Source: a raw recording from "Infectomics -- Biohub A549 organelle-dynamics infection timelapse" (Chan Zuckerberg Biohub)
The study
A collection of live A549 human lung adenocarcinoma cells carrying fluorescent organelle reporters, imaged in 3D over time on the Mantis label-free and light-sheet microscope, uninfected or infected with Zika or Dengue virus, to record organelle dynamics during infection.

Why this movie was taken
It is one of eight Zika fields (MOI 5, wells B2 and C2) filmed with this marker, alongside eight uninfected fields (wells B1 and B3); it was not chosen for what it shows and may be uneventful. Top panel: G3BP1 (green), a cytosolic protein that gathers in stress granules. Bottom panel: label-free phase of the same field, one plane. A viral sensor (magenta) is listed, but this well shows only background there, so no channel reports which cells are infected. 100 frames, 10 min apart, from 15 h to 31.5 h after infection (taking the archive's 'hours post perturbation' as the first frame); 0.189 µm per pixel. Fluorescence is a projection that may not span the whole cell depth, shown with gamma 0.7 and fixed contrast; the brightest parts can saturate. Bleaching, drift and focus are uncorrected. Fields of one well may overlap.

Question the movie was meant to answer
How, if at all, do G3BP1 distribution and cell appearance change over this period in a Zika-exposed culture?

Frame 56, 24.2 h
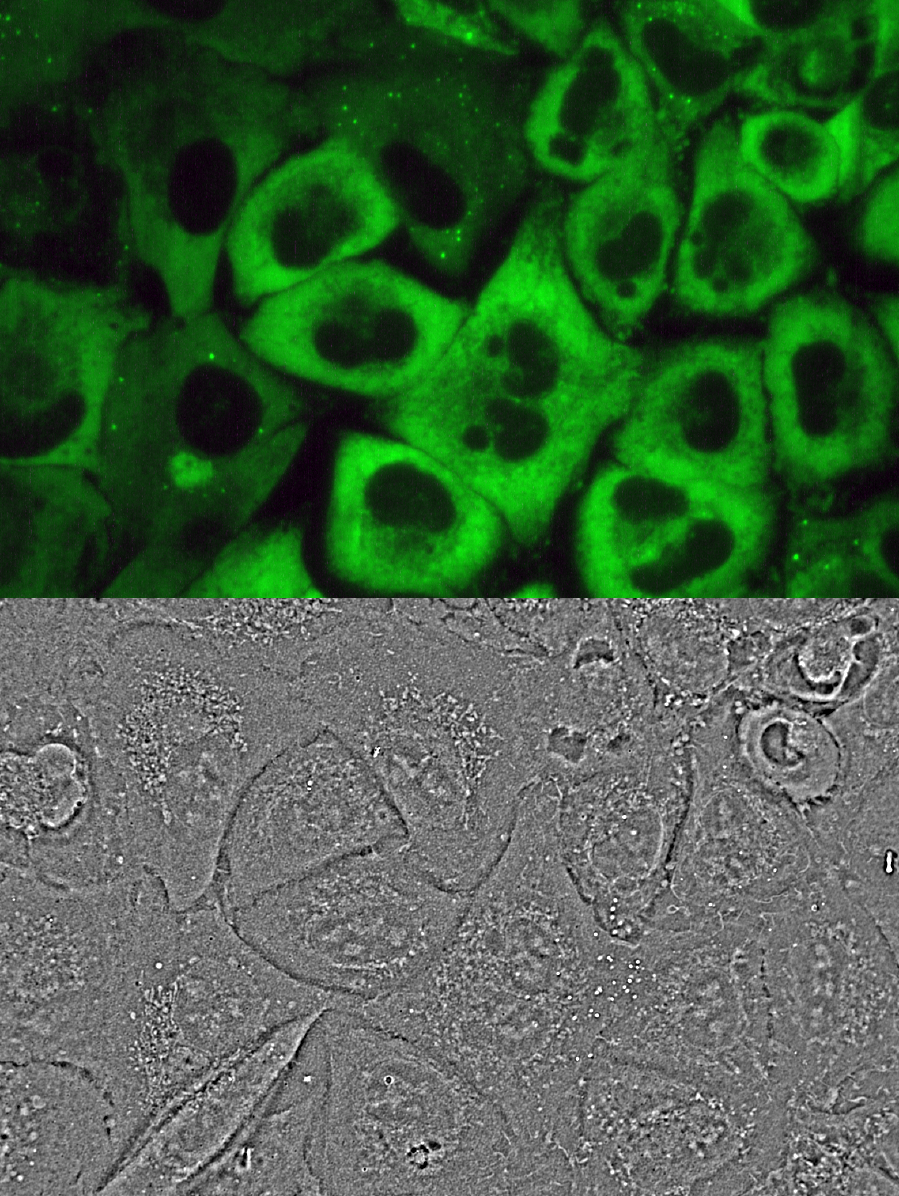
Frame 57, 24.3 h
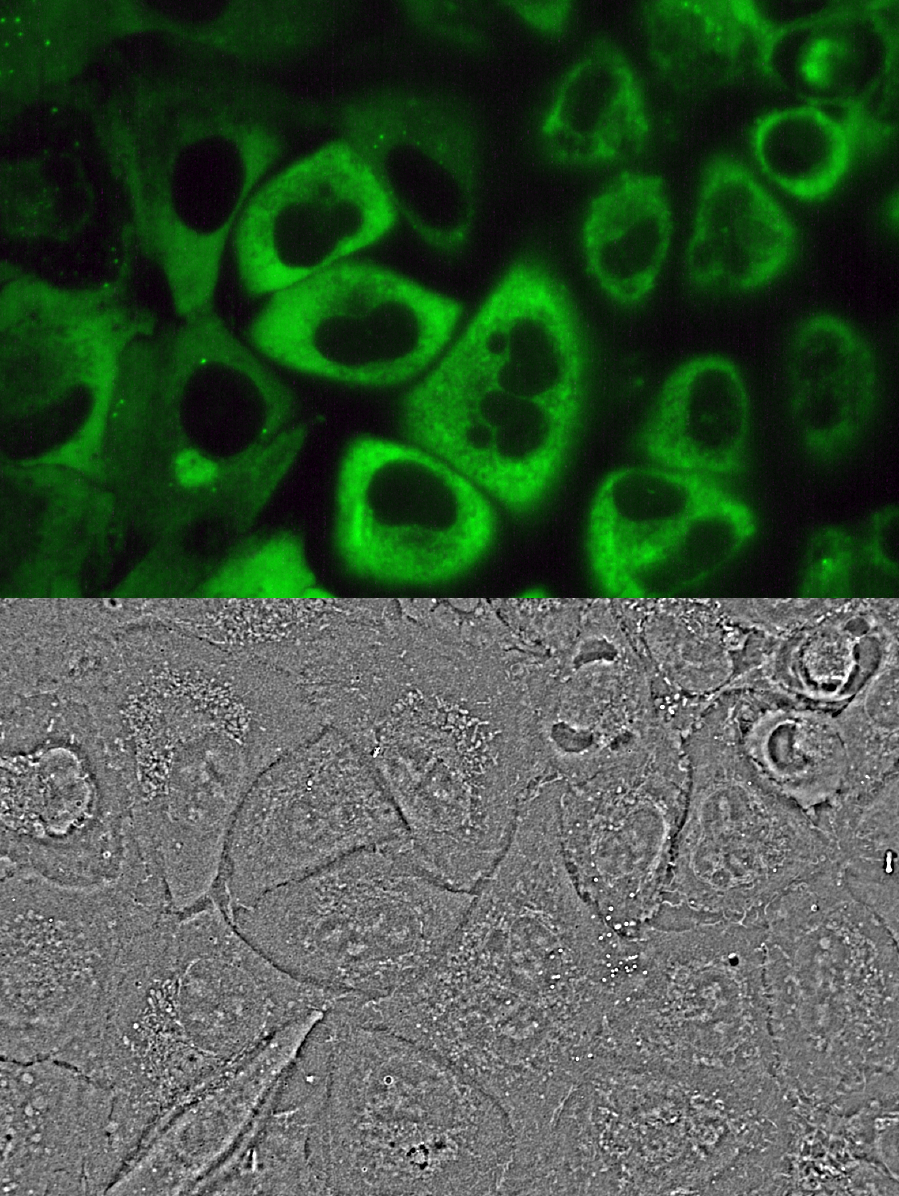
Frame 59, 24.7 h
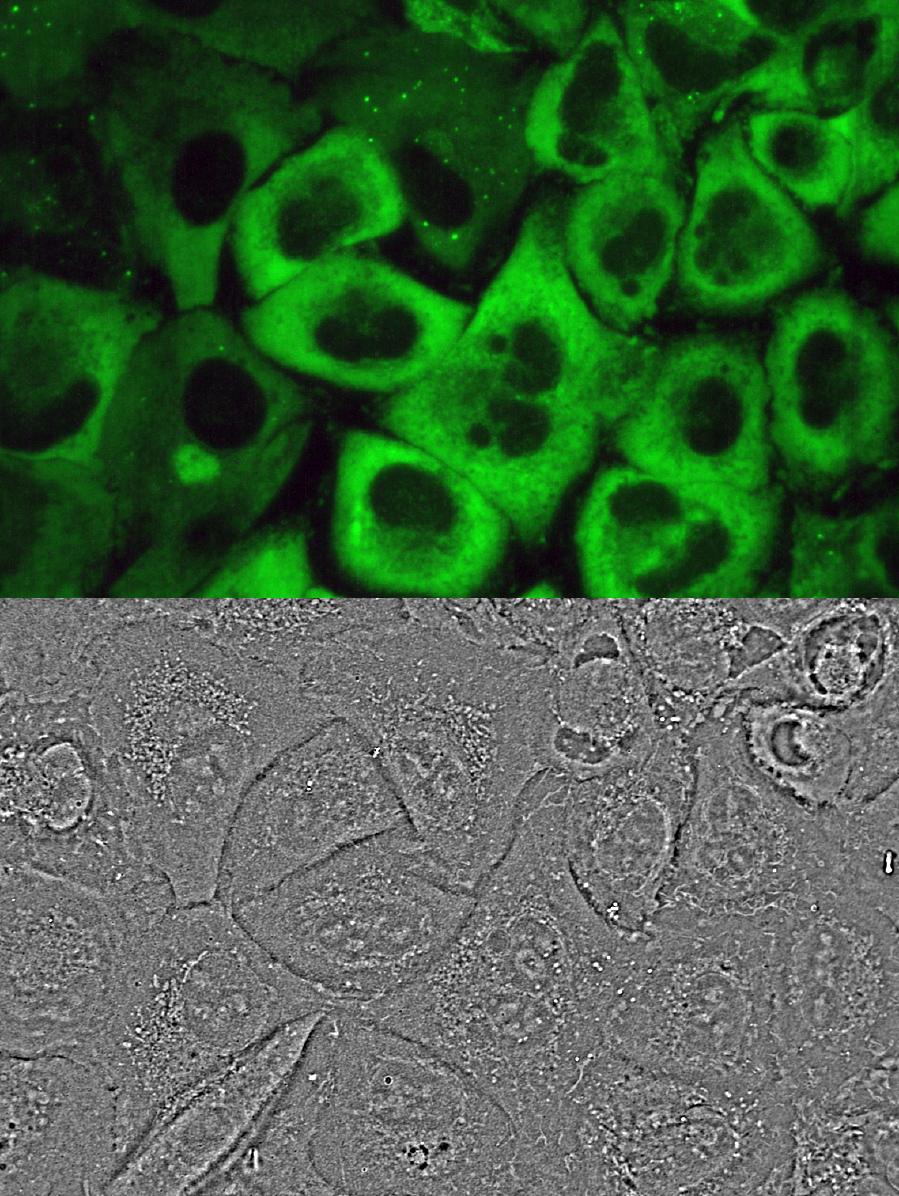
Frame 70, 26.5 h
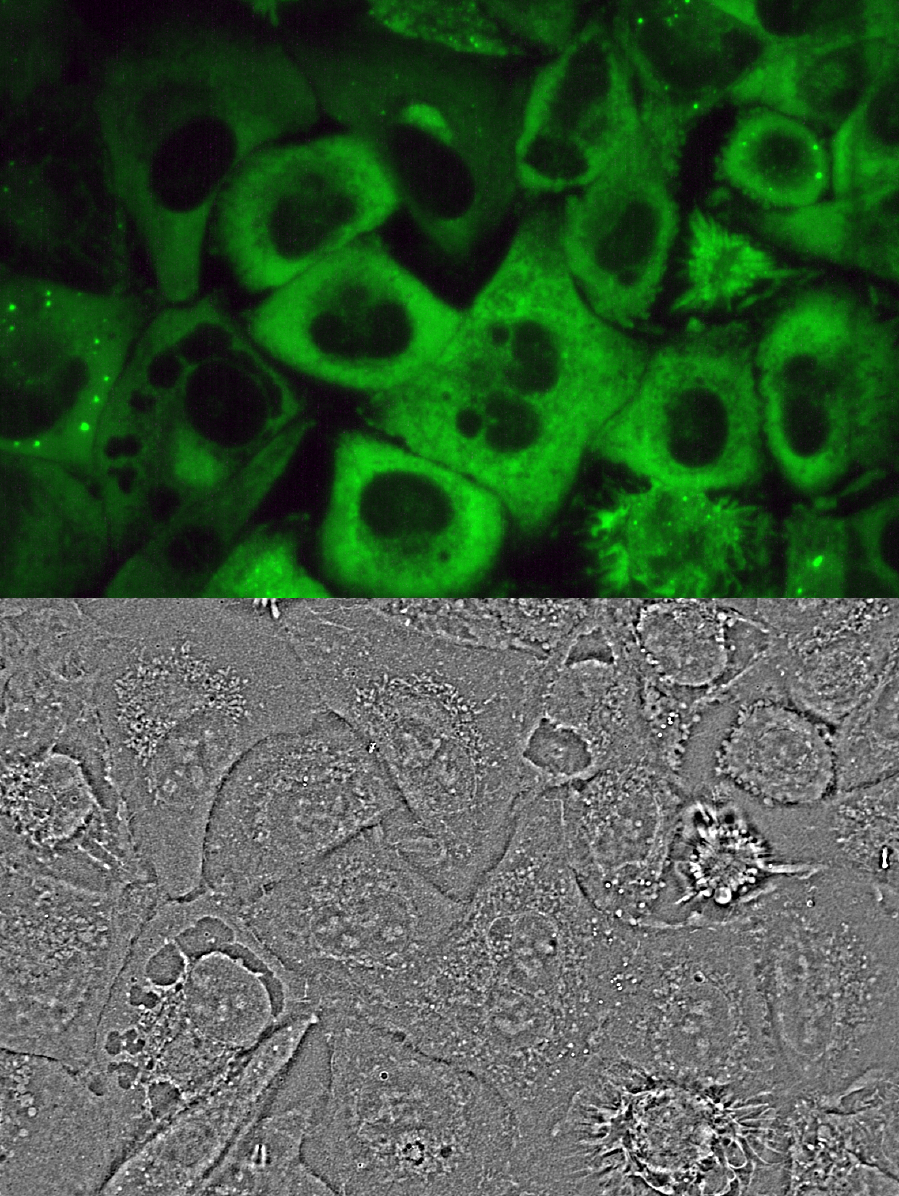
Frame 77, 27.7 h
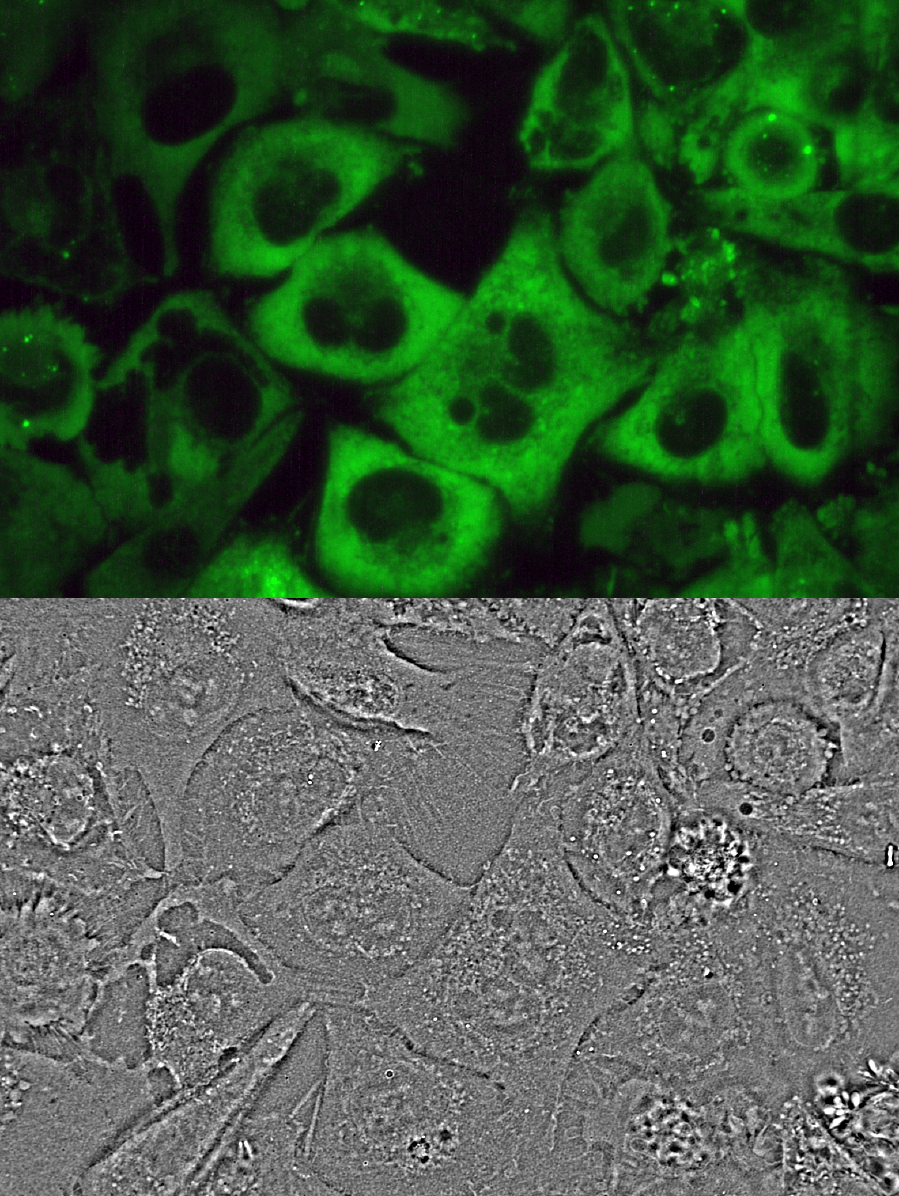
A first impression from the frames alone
Loss of large vacuoles coincides with G3BP1 granule onset, and the cells survive it. Seen: in two cells G3BP1-free vacuoles lose their outlines as fine puncta appear, within about 10-20 min; a third cell is probably similar. In the left-of-centre cell G3BP1 enters the vacuole spaces, the cytosol dims, and the juxtanuclear patch breaks into grains in the same step. Cavities later re-form in at least two cells, so this is not simply terminal lysis. Inference: rupture or emptying of the vacuoles could dilute the cytosol or release calcium, oxidants or viral RNA, stalling translation; a common upstream stress could cause both. Zika-linked vacuolation is reported, but the background does not describe a vacuole-collapse/granule coupling.

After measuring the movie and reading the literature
Some giant vacuoles shrink as G3BP1 dots appear
In 6 of 13 vacuole-bearing cells examined in five Zika-exposed fields, clear spaces in the cell were seen to shrink or fill within about 20 minutes of dots of the stress-granule protein G3BP1 appearing, but 4 of the 13 kept most of their spaces, and other cells made the dots with no large spaces at all.

What could not be settled comes first. There is no 3D stack, no ER or infection marker, and no blind count of all cells, and an automatic search for vacuole filling at granule onset found no excess in any Zika field. That search missed two of the three cells in question, so it does not exclude the link, but it does not support it.

What is seen is nevertheless striking in single cells. In the upper-right cell, vacuole walls are sharp in both channels at f44; puncta appear at f45 and the walls are gone by f45-47. A neighbour moves beside it and the filled space ends brighter than the cell's own cytosol, so mixing is not proven. In the left-of-centre cell, vacuoles that had grown for two hours begin to fill at f81, puncta rise from 27 to 72, the juxtanuclear patch falls from 64 to 36 and breaks into grains, and a gap outside stays black. Lasting cytosol dimming, claimed by the first reader, is not shown there. The left-edge cell fills only weakly. All three are still present about 3 h later.

I then boxed 13 vacuolated cells in five Zika fields, from two wells. By eye, 6 lost vacuole space near granule onset, 2 partly, 1 beforehand, and 4 kept most of it. Measured dark area fell in 10 of 13; leaving out the first three, in 7 of 10 (p=0.011, or 0.026 against later times). Two cells rose clearly (+0.30 and +0.32), the measure disagrees with my eye in two, and three onsets were mistimed. Cells were chosen by eye, so these numbers describe and do not prove.

The link is loose. Many cells make granules with no large vacuole, and the left-of-centre cell did so earlier itself. A shared upstream change in some cells is my preferred inference (about 45%), with chance overlap plus selection next (30%). Vacuole loss as the trigger (15%) has one cell in favour, whose moat shrank before puncta were clear. The projection could produce part of the apparent filling, though not the new puncta.

The one uninfected field opened shows neither feature, so it cannot test their coupling. The archive has no paper. The nearest paper I opened and read in part, PMC5225315, reports suppressed granule formation in Zika infection; PMC10686833, known from its abstract, links damaged endolysosomes to granules. What remains new is the live timing. An ER-lumen marker with G3BP1 in 3D, scored blind at one-minute intervals, would decide it.

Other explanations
1. Chance overlap of two common late states plus selection by eye (about 30%). For: onsets and vacuole changes are both frequent; vacuole loss also occurs in dying cells (B2_000001 f64-65, C2_000000 f46-52); the automatic test is negative. Against: within-cell comparison.
2. Vacuole loss triggers the granules (about 15%). For: X's moat shrinks over f54-64 before puncta at about f65; A's cytosol dims first. Against: granules without vacuoles; 4 of 13 persist through onset; B's edges contract over 2-3 frames rather than bursting.
3. Optical or projection effect (about 10%): flattening, cytoplasm or a neighbour moving over the vacuole, or vacuoles leaving the layer. For: projection may not span the cell, phase is one plane, A's box ends brighter than its cytosol, box means barely change (39.4 to 40.6, 21.4 to 22.0, 32.5 to 32.4 in A, B, P). Against: outlines go in both channels in A and B; new puncta and patch dispersal are not explained by height alone.
4. Focus, bleaching or saturation: under 5%. Field median steady across the three onsets; B's outside gap stays black; the defocused f57 is not an onset.
A translational-arrest version (lower ER load deflating ER vacuoles) is one form of the main explanation and is untested.

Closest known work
Nearest opened and read in passages: PMC5225315. DENV/ZIKV suppress host translation and stress-granule formation. Same: virus and granule theme. Differs: no live vacuole/granule timing in the passages. It cites Ruggieri 2012 on oscillating stress granules in virus infection, seen only as a reference.
Nearest in idea: PMC10686833 (opened, but my search words returned no passage; known from its abstract). Stress granules form at and plug damaged endolysosomes. Differs: not giant vacuoles, not Zika; here puncta are cell-wide.
PMC6613768 (opened, only reference passages returned; abstract): ZIKV disrupts arsenite-induced granules.
PMC10653888 (not opened, abstract): PKR-dependent eIF2alpha phosphorylation peaks at 24 h.
PMC6385239 (not opened, abstract): drug-induced vacuoles blocked by cycloheximide.
PMC6971992 (not opened, abstract): Zika and the ER.
Left as new: the live timing of vacuole shrinkage against G3BP1 puncta in single cells. Zika-induced vacuolation itself is known to me from memory; the primary paper was not found.

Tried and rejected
Raw puncta counts in fixed boxes: too noisy. First automatic test gave no output. Second automatic test: no excess filling in any of five Zika fields; it missed A and C and picked suspected stage jumps at C2_000000 f37, so it does not exclude the link and does not support it. Selection by filling alone: mostly mitosis, moving cells and closing gaps, with some vacuole loss in dying cells. Selection by granules alone: gave cases and counterexamples; in the uninfected field it gave only edges, fibres and faint texture. Not run: blind scoring, corrected onsets for Q, R and X, vacuole masks without nuclei, 3D stacks.

